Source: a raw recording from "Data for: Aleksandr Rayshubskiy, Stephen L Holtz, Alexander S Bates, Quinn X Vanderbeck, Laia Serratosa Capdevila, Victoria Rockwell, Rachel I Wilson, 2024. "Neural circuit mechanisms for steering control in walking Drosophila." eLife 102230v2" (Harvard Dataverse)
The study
The deposit accompanies work on neural circuits for steering. This part holds 177 two-photon volumetric trials of the central complex, from four experimental and four control flies. File names suggest that pump puffs (presumably ATP) were meant to activate P-EN1 neurons through the channel P2X2 while E-PG compass neurons were imaged; controls lack the P-EN1 driver. All of this is inferred.

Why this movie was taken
It is one trial of that collection, not chosen for its content. Experimental fly 19, living, inferred to be tethered on a ball; inferred GCaMP6f in E-PG neurons and P2X2 in P-EN1 neurons. No pulse is logged on the presumed puff channel. Top: green is inferred GCaMP6f, magenta the red detector (source unknown). Bottom: green dF/F of the same field, black-red-yellow-white for 0 to 1.0, relative to each pixel's 20th percentile. 250 frames, 0.2421 s each, 0 to 60.5 s; each averages 3 volumes of 16 planes (nominal step 5 µm), so depths overlap. Spatially smoothed, fixed contrast, no motion correction: brain movement can also alter dF/F. Neuropil is unnamed (possibly the ellipsoid body seen obliquely); orientation and scale are unknown. Walking is not shown.

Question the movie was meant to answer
Without a logged puff, does the green signal change over the minute, and if so where and when?

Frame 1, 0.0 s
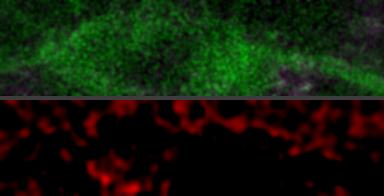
The labelled cells are probably E-PG compass neurons, whose calcium GCaMP6f reports. In other work, each E-PG neuron samples one wedge of the ellipsoid body and sends output to the protocerebral bridge and gall [PMC5440168]. Local recurrent excitation and broad inhibition confine their activity to a single bump that tracks heading. P-EN1 neurons, driven by turning signals, feed back onto neighbouring wedges and push the bump around. Here P-EN1 cells presumably carry P2X2, an ATP-gated cation channel, so a puff would depolarise them and test whether the compass shifts. With no puff logged, this trial asks what the network does on its own.

At the start, GCaMP fills an arching neuropil, possibly the ellipsoid body seen obliquely, with a paler core. A strong neurite-like band leaves one side and a fainter one leaves the other; these may be neurites heading for the paired galls. The limb nearest the strong band is brightest, yet its dF/F is almost zero, so its calcium is near its own low level for this minute; the brightness may reflect dense arbors, strong expression or high resting calcium. The opposite limb shows a modest patch of raised dF/F along its lower part, perhaps a weak bump. Similar speckle over the dim surroundings is probably noise on a low baseline, so one frame cannot establish a heading signal. Persistence or coherent movement of that patch would.

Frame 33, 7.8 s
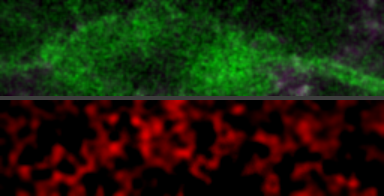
The E-PG population has not formed a clear travelling bump, but calcium in the limb next to the neurite-like band is recovering. This limb sits at its lowest level until about 4.5 s, then its GCaMP signal climbs by roughly 40% and levels off by 5.6 s. The dF/F display clips most of this rise, because it happens below each point's reference level. Noise alone should lift most pixels above their 20th percentile in most frames, so a limb this low was probably inhibited or weakly driven, and must be brighter for much of the remaining minute. The tissue outline is steady during the recovery, so returning calcium explains it better than movement.

The opposite limb carries slightly raised dF/F, clearest around 1.7 to 2.2 s at about a tenth above its low level, then blends into the speckle. The crown of the arch also rises from near zero by 1.2 s, but the brain is still settling by about 2% of the field height then, which may explain it. A weak, broad bump on that side remains possible, but the patch neither sharpens nor moves coherently, so my earlier bump reading is weaker. The quiet, recovering limb is the firmer evidence for spatially uneven activity.

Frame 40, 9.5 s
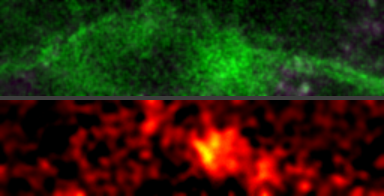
The E-PG arbors in the formerly quiet limb, next to the neurite-like band, switch on abruptly. They remain low through 9.0 s, then a coherent block of raised dF/F fills much of the limb at 9.2 s. By 9.5 s it is stronger and more compact, peaking at about 0.6 to 0.7 on the side facing the paler core, with a smaller patch toward the band. This is the first bump-like event, and such a fast onset suits a burst of firing reported by GCaMP6f.

The burst sits in the middle of the limb and its lowest inner corner soon drops out, so only some of the E-PG wedges sampled here take part. The opposite limb stays within its ordinary flicker, so this burst gives no evidence of competition between the two sides. The activity appears in place, with no visible travel around the arch. With no puff logged, internal or turning-related drive probably triggered it. The outline of the arch holds still across the onset, which makes sideways movement an unlikely cause. The limb had already recovered from its early low a few seconds before, so the burst rises from a raised level.

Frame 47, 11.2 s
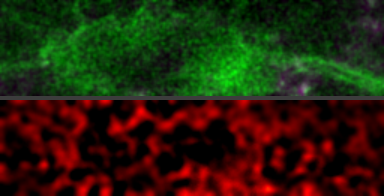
The E-PG burst ends as quickly as it began, then briefly revives. The limb beside the neurite-like band still peaks near 0.7 dF/F at 9.7 s, now slightly farther from the paler core, then weakens at 10.0 s and is nearly gone by 10.2 s. Loss of most of the signal within about half a second fits firing that stopped while GCaMP6f released its calcium. A second rise at 10.4 to 10.9 s lifts the middle of the limb to more than half the first burst's average before fading, probably renewed drive to the same wedges.

A faint patch toward the crown at 10.2 s is little above flicker, and no neighbouring part of the arch clearly takes over by 11.2 s. This still looks like a transient in place rather than a heading bump handed on to the next wedges. A sustained bump could still lie outside these averaged depths or below the field.

At 11.2 s the signal in the limb is weak and sits toward its lower edge, while the arch outline has hardly moved. The change of place therefore probably reflects which E-PG arbors are active, not displaced tissue.

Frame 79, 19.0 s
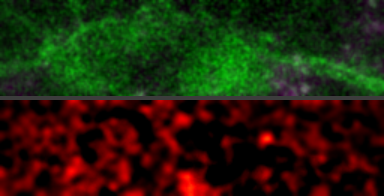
The E-PG population shifts its activity from one limb to the other along the lower edge of the arch, the best evidence so far for a bump moving round a ring-like network. As the limb beside the neurite-like band falls from 11.7 s, activity appears at 11.9 s beneath the paler core and at the foot of the opposite limb. That limb then peaks at 12.1 to 12.4 s, locally 0.6 to 0.7 dF/F, while the band-side limb drops by about 30%, back to its early low. Broad inhibition, or the bump's departure, could explain this pairing.

The activity fades over about 1.5 s, and at 13.3 to 13.8 s part of it again lies along the edge beneath the core. The middle of the band-side limb fires weakly at 15.6 to 16.1 s, with a second focus toward the band. From 16.7 s its lower inner corner builds, and at 17.7 s the limb lights up, strongest there at about 0.8. By 19.0 s only a small patch remains at that corner.

The lower-edge positions suggest that a bump passed through the part of the ring just below the field. The outline stays still, so displacement cannot produce this sequence, and my "transient in place" reading is less secure. No bump crosses the crown.

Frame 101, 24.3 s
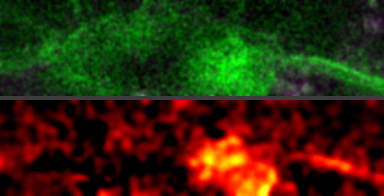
The E-PG arbors beside the neurite-like band fire their broadest burst so far. Until 23.3 s this limb shows modest, fluctuating activity, confined mainly to its lower part, with a brief weak rise through its middle near 21 s. The lower inner corner is up again by 23.8 s. Between 24.1 and 24.3 s the middle jumps about fourfold, so that most of the limb reaches 0.7 to 0.9 dF/F while the inner corner falls. Activity moving from the lowest arbors into neighbouring ones would suit a bump shifting round the ring; in other work an E-PG bump spans roughly 100° [PMC5440168], wide enough to fill this limb. The opposite limb is lower by only a few per cent, weak support for inhibition.

One strand of the band rises too, to roughly 0.5, while the strand running beside it does not change. Two neighbours at the same depth would both change with focus, so the rise is probably calcium in neurites of the active E-PG cells. It begins with the lower-corner activity at 24.1 s.

The lower-edge signals, including that at 19.9 to 20.1 s, occur while the outline is still. They therefore probably report firing of E-PG arbors at the field's border, not displacement.

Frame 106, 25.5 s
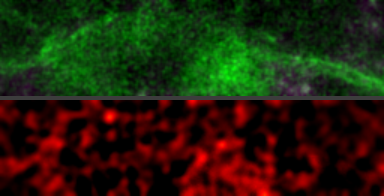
The E-PG burst beside the neurite-like band winds down over about 1.2 s, with no bump passed along the arch. The limb holds near 0.7 to 0.8 dF/F at 24.5 s, weakens through 24.8 and 25.0 s, and still averages roughly 0.4 to 0.5 in its stronger parts at 25.3 s before sinking almost into the flicker by 25.5 s. This is slower than the ending near 10 s and probably too slow for GCaMP6f simply releasing calcium after an abrupt stop, so firing more likely tapered. The lower outer edge stays strongest to the end, and since the outline hardly moves, this probably reflects uneven activity among E-PG wedges.

The opposite limb shows only flicker and does not recover measurably as the burst ends, so relief from inhibition is not supported here.

The active strand of the band loses about half its rise by 24.5 s, then holds that level through 25.3 s and drops with the limb at 25.5 s. Its neighbouring strand stays flat. Neurite calcium tied to the E-PG activity fits this better than a focus shift; the early partial fall coincides with the lower inner corner going quiet.

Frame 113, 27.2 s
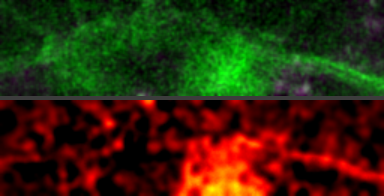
The E-PG arbors beside the neurite-like band fire again, less than two seconds after their last burst faded. That limb does not go fully silent: its lower part keeps weak, patchy activity from 25.8 to 26.7 s. It then jumps at 27.0 s, mostly low down, with a spot near 0.75 dF/F facing the paler core. By 27.2 s the upper limb has joined at about 0.4, with the lower part at 0.6 to 0.7. The upper limb never darkens in exchange, and its GCaMP signal brightens, so calcium fits better than displacement.

The lower arbors lead here, as they did before the burst at 24.3 s. A heading bump may therefore be entering from across the field's lower border, though recruitment of neighbouring E-PG groups within the limb could look the same. The whole field does sit slightly off its usual position, by under 1% of its height, too little to create this pattern. The opposite limb stays within its flicker, so inhibition is not tested by this onset.

The active strand of the band stands out at 26.2 s, when only the lower arbors are active, and rises further with the burst. It probably carries calcium from those lower E-PG cells as well as from the rest of the limb.

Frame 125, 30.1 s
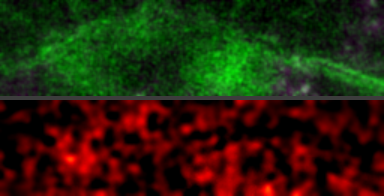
The E-PG arbors beside the neurite-like band sustain their strongest and longest burst so far, nearly 3 s from its onset, before falling silent. Activity peaks near 0.9 to 1.0 dF/F at the lower inner edge at 27.7 s. Within half a second that corner is nearly dark, and by 28.2 s the activity occupies the middle of the limb and a second focus at its lower outer edge. Drive is probably passing between neighbouring groups of E-PG cells, as when a bump advances round the ring. The activity shifts by far more than the outline does, under 1% of the field height, so tissue movement cannot account for it.

Both foci weaken together, persist until about 29.9 s, and are almost gone by 30.1 s, suggesting that firing stopped abruptly. The lower inner corner does not take part again at the end, so this bump enters low and fades in the middle of the limb instead of leaving the way it came. The opposite limb stays low during the burst and brightens by a few per cent afterward, fitting mild release from inhibition, though without a clear bump. The active strand of the band rises and fades alongside the burst while its neighbour stays flat, supporting neurite calcium.

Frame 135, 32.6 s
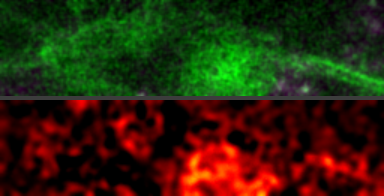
The E-PG arbors beside the neurite-like band begin another burst only about a second after the last one ended. Weak, patchy activity lingers low in this limb through 30.9 s. By 31.3 s its lower edge reaches about 0.8 dF/F, and the activity then stays confined there, favouring the inner corner at 32.1 s. By 32.6 s it has spread up through much of the limb at roughly 0.5 to 0.7. The tissue outline is still at 31.3 s, so the low position reports which E-PG arbors are firing.

The lower arbors lead again, as at 27.0 s, this time by more than a second. That supports the guess that a bump enters from below the field; recruitment within the limb could look the same. The opposite limb's lower part is a few per cent lower by 32.6 s, weakly suiting inhibition, while its upper part keeps modest flicker. The active strand of the band rises at 31.3 s, sags at 31.8 and 32.1 s while activity is confined to the lower corner, then rises most at 32.6 s when the middle of the limb joins. Its calcium therefore follows the whole limb loosely, and its silent neighbour argues against a focus change.

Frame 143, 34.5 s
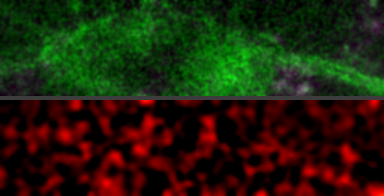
The E-PG arbors beside the neurite-like band reach a limb-wide peak, then taper off, completing a burst of about 3 s, similar in length to the last. At 32.8 s much of the limb is at 0.7 to 0.9 dF/F and its GCaMP signal brightens, fitting strong, shared firing. By 33.3 s the signal is weaker, with a focus at the lower outer edge. The limb then fades to roughly 0.4 by 34.3 s, too gradual for an abrupt stop in firing, so drive probably waned.

The remaining signal vanishes by 34.5 s, a fast last step that suits firing finally stopping; the outline does not shift at that moment. The lower inner corner, which led this burst, fades early, while the middle and outer limb hold on. As in the previous burst, activity seems to pass from the lower corner into the limb and die there, with no sign of a bump leaving below the field.

The opposite limb's lower part stays a few per cent low during the burst and regains modest flicker by 34.5 s, compatible with mild release from inhibition. The active strand of the band weakens with the limb but stays raised through 34.3 s, then drops with it, so its calcium again tracks the E-PG arbors.

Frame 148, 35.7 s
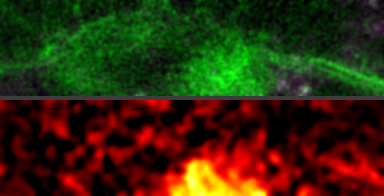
The E-PG arbors beside the neurite-like band fire again within about half a second of falling silent. Their lower edge rises to roughly 0.5 dF/F at 35.0 s and grows slowly through 35.2 s, when the edge beneath the paler core is also raised. By 35.5 s a focus at the lower inner edge approaches 1.0, and by 35.7 s activity fills the lower limb at about 0.7 to 0.9, with weaker signal climbing its outer side.

This is again a low-first onset, following those near 27.0 and 31.3 s. The spacing of about 4 s suggests a recurring drive, perhaps turning bouts, though walking is not shown. Because the earliest activity extends beneath the core, toward the part of the ring outside the field, a bump entering from below becomes more plausible.

Tissue movement contributes little: the outline shifts by well under 1% of the field height while the active zone climbs much farther. The active strand of the band brightens with the limb and its neighbour does not, which favours calcium over focus. The opposite limb does not dim during this onset, so this burst lends inhibition between the limbs no support.

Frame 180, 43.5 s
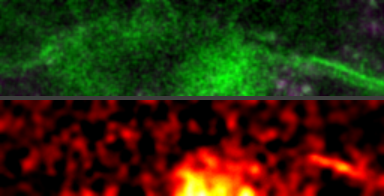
The E-PG arbors beside the neurite-like band finish one burst, nearly fall silent and become active again. Roughly 0.5 dF/F remains through much of the limb at 36.9 s; by 37.6 s the middle has faded while the lower inner corner stays active, and the whole limb dips close to baseline only briefly at 38.4 s. It brightens again from 39.0 s, broadly at 0.6 to 0.8 by 39.6 s, with a second peak near 40.3 s, fitting shared firing. This onset comes about 4 s after the last, again suggesting recurring drive.

The middle of the limb weakens by 41.3 s, and from 41.6 s activity gathers at the lower inner corner, near 1.0 by 43.5 s, extending along the edge beneath the paler core. The outline does not shift with it, so the bump has probably moved back toward the part of the ring below the field.

The active strand of the band rises and falls with the limb here while its neighbour changes little, which fits neurite calcium. At 40.8 s the opposite limb rises by about a tenth overall, with patches near 0.4, while this limb is active, so inhibition between them is not strictly all-or-none.

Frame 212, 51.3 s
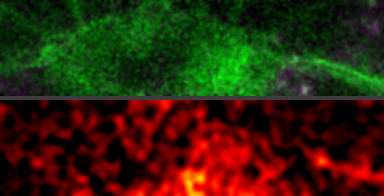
The E-PG arbors beside the neurite-like band are active through almost all of these eight seconds, but the activity moves within the limb. It sits low at 43.5 s, spreads through the middle around 44.3 s, then returns to the lower inner corner and the edge beneath the paler core from 44.7 to 47.4 s. At 48.1 to 49.3 s it fills the middle and outer limb, near 1.0 dF/F, as the inner corner dims. By 50.1 s it is low again, and at 51.3 s it has faded to about 0.4 except at the lower inner edge.

The active zone travels roughly 15% of the field height while the outline and band move by less than 1%. A small bump shift back and forth between neighbouring E-PG groups is the simplest reading, and the visits to the middle still come 4 to 5 s apart. There is no handover to the opposite limb, which keeps ordinary flicker.

From about 49.6 s the limb also flickers, dropping close to baseline for single time points at 50.3 and 51.0 s. The active strand of the band stays bright through both positions and dips at the same moments, while its silent neighbour does not. This looks like a change in the labelled arbors, though it is faster than GCaMP6f would be expected to follow.

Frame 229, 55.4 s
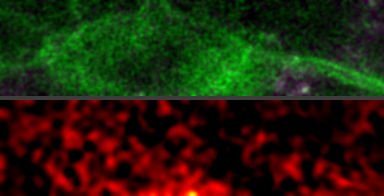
The E-PG arbors beside the neurite-like band go nearly quiet, then fire one of their strongest bursts. At 52.0 to 52.2 s little more than the lower inner edge stays active. By 52.7 s the middle of the limb reaches 0.7 to 0.8 dF/F, and by 53.5 s nearly the whole limb is at 0.8 to 1.0. The opposite limb's lower part is slightly low meanwhile, compatible with mild inhibition.

The signal more than halves by 53.9 s, suggesting an abrupt drop in firing. At 54.2 s activity is spread thinly over the whole arch: the crown makes its largest rise of the trial so far, by about a fifth, and the opposite limb gains about a tenth, while the band-side limb keeps a similar level. This may be a weak, broadened bump, or E-PG wedges released from inhibition as the burst collapsed; the surroundings do not brighten with it. A last burst at 54.9 s centres on the lower inner corner, near 0.9, and by 55.2 s the limb is silent. At 55.4 s a faint lower-edge signal remains, with the outline still.

One strand of the band rises with the burst while the other stays constant, so the band looks like a single strand at 53.5 s and two at 55.4 s. Neurite calcium accounts for that change without any shift in depth.

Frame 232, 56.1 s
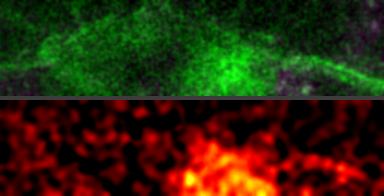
The E-PG arbors beside the neurite-like band fire again, almost immediately after going quiet. Their lower edge rises to about 0.5 dF/F at 55.6 s, then the lower half of the limb jumps to 0.8 to 0.9 at 55.9 s. By 56.1 s activity reaches mid-limb at roughly 0.5 to 0.7 while the lower inner corner eases. The GCaMP signal brightens across much of the limb, so calcium probably drives the rise.

This repeats the low-first onset, and the faint lower-edge signal at 55.4 s was probably its first sign. The edge beneath the paler core is also raised until 55.9 s, then drops as the limb fills. The upward spread could be recruitment of neighbouring E-PG groups or, as in the earlier bursts, a bump entering from below the field. The outline of the arch barely moves over these time points, so displacement does not explain the climb.

The opposite limb slips back by several per cent from its level just before the burst, weakly compatible with broad inhibition. One strand of the band rises to about 0.4 to 0.5 with the burst while its neighbour stays flat, again consistent with calcium in the active cells' neurites.

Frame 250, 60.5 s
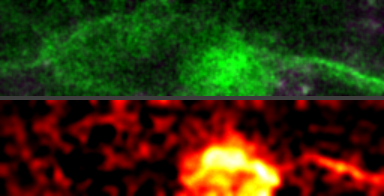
The E-PG arbors beside the neurite-like band keep firing to the end, but in short surges with near-pauses between them, and the trial closes mid-burst. Activity fills much of the limb at 0.8 to 1.0 dF/F by 56.9 s, drops at 57.8 s, returns at 58.1 to 58.3 s, and is almost lost at 58.8 s. It favours the lower limb at 59.8 s and nearly disappears again at 60.0 s. By 60.5 s the middle and outer limb reach the top of the scale, the strongest mid-limb signal of the trial, and GCaMP itself brightens strongly. Some of these drops come and go within one time point, faster than GCaMP6f would be expected to follow, so their cause is unsettled.

The opposite limb's lower part is slightly low at both peaks, compatible with mild inhibition. The active strand of the band surges and dips with the limb beside a strand that stays flat, which fits calcium in E-PG neurites.

Without a logged puff, then, the signal does change: this limb is quiet at first, bursts from 9.2 s, and is active far more often after about 24 s. Its activity shifts repeatedly between the lower inner corner and the middle of the limb, as a small bump movement would, but no bump is seen circling the whole arch.

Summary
E-PG neurons, probably the cells reported here by GCaMP6f, form the fly's compass. In other work, local excitation and broad inhibition keep one activity bump in the ellipsoid body, and P-EN cells move it when the fly turns [PMC5440168]. With no puff logged, the network apparently ran on its own drive.

The limb beside the neurite-like band was quiet until about 4.5 s, recovered, then fired its first burst at 9.2 s. Activity next shifted along the lower edge of the arch (11.9 s) into the opposite limb, its one strong rise (12.1 to 12.4 s), while the band-side limb fell back to its early low. The band-side limb fired weakly at 15.6 s and clearly at 17.7 s. From 24.3 s it peaked nine times, 3 to 5 s apart, through 56.6 s, and the trial closed in another burst at 60.5 s. Near-silences came at 30.1, 34.5, 38.4, 52.2, 55.2 and 58.8 s. At 54.2 s the crown and opposite limb rose weakly as a burst collapsed. Activity therefore settled on one side, rocking between the limb's lower inner corner and its middle, and no bump was seen circling the arch.

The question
Yes: without a logged puff, the green signal changes, chiefly in the limb beside the band. Averaged over the limb, it is never above 0.2 dF/F in the first 6 s, but it is above that level about three-quarters of the time after 36 s.

Movement is a poor explanation. After the first two seconds the outline of the arch shifts by less than 1% of the field height, while the active zone moves by 15% or more. One strand of the band brightens with the limb (correlation 0.92) while the strand beside it stays flat, so a focus change is unlikely and neurite calcium likely. Local tilt inside the limb is not fully excluded, and some drops after 49 s are faster than GCaMP6f should follow.

The cause is unresolved: walking is not shown and an unlogged puff cannot be excluded. P-EN1 activation is not required for such bursts. A control fly without the P-EN1 driver (fly01, trial 2, with logged puffs) shows larger bursts that alternate between its limbs. Another experimental no-puff trial (fly23, trial 24) shows no limb burst, so the pattern is not universal.

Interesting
First, bursts start at the lower inner corner and then move up the limb (clearest at 27.7, 31.3, 35.5 and 55.9 s). At all nine peaks of the middle limb from 24.5 s, the corner was relatively stronger about a second earlier. A bump could be entering from the part of the ring below the field, or neighbouring E-PG groups could be recruited in turn. My confidence that the activity moves is high, but only moderate that it is a heading bump. Imaging the whole ring with ball rotation would test this.

Second, the opposite limb's lower part tends to be lower when the band-side limb is active (correlation about -0.3 after 14 s), suggesting competition. The difference is only about 2%, the large exchange at 12.4 s happened once, and both limbs were active at 40.8 s, so my confidence in inhibition is low to moderate. Silencing ring-neuron or Delta7 output while imaging the whole ring would test it.

Third, the middle of the limb is revisited about every 4 s from 24 to 57 s. Repeated turns swinging a bump back and forth could set this pace, as could a changing behavioural state; in other work the E-PG bump also strengthens with turning speed [PMC5440168]. My confidence in the rhythm is moderate, with nine cycles, and low in its cause. Aligning every frame with ball rotation, across no-puff trials and controls, would separate these.

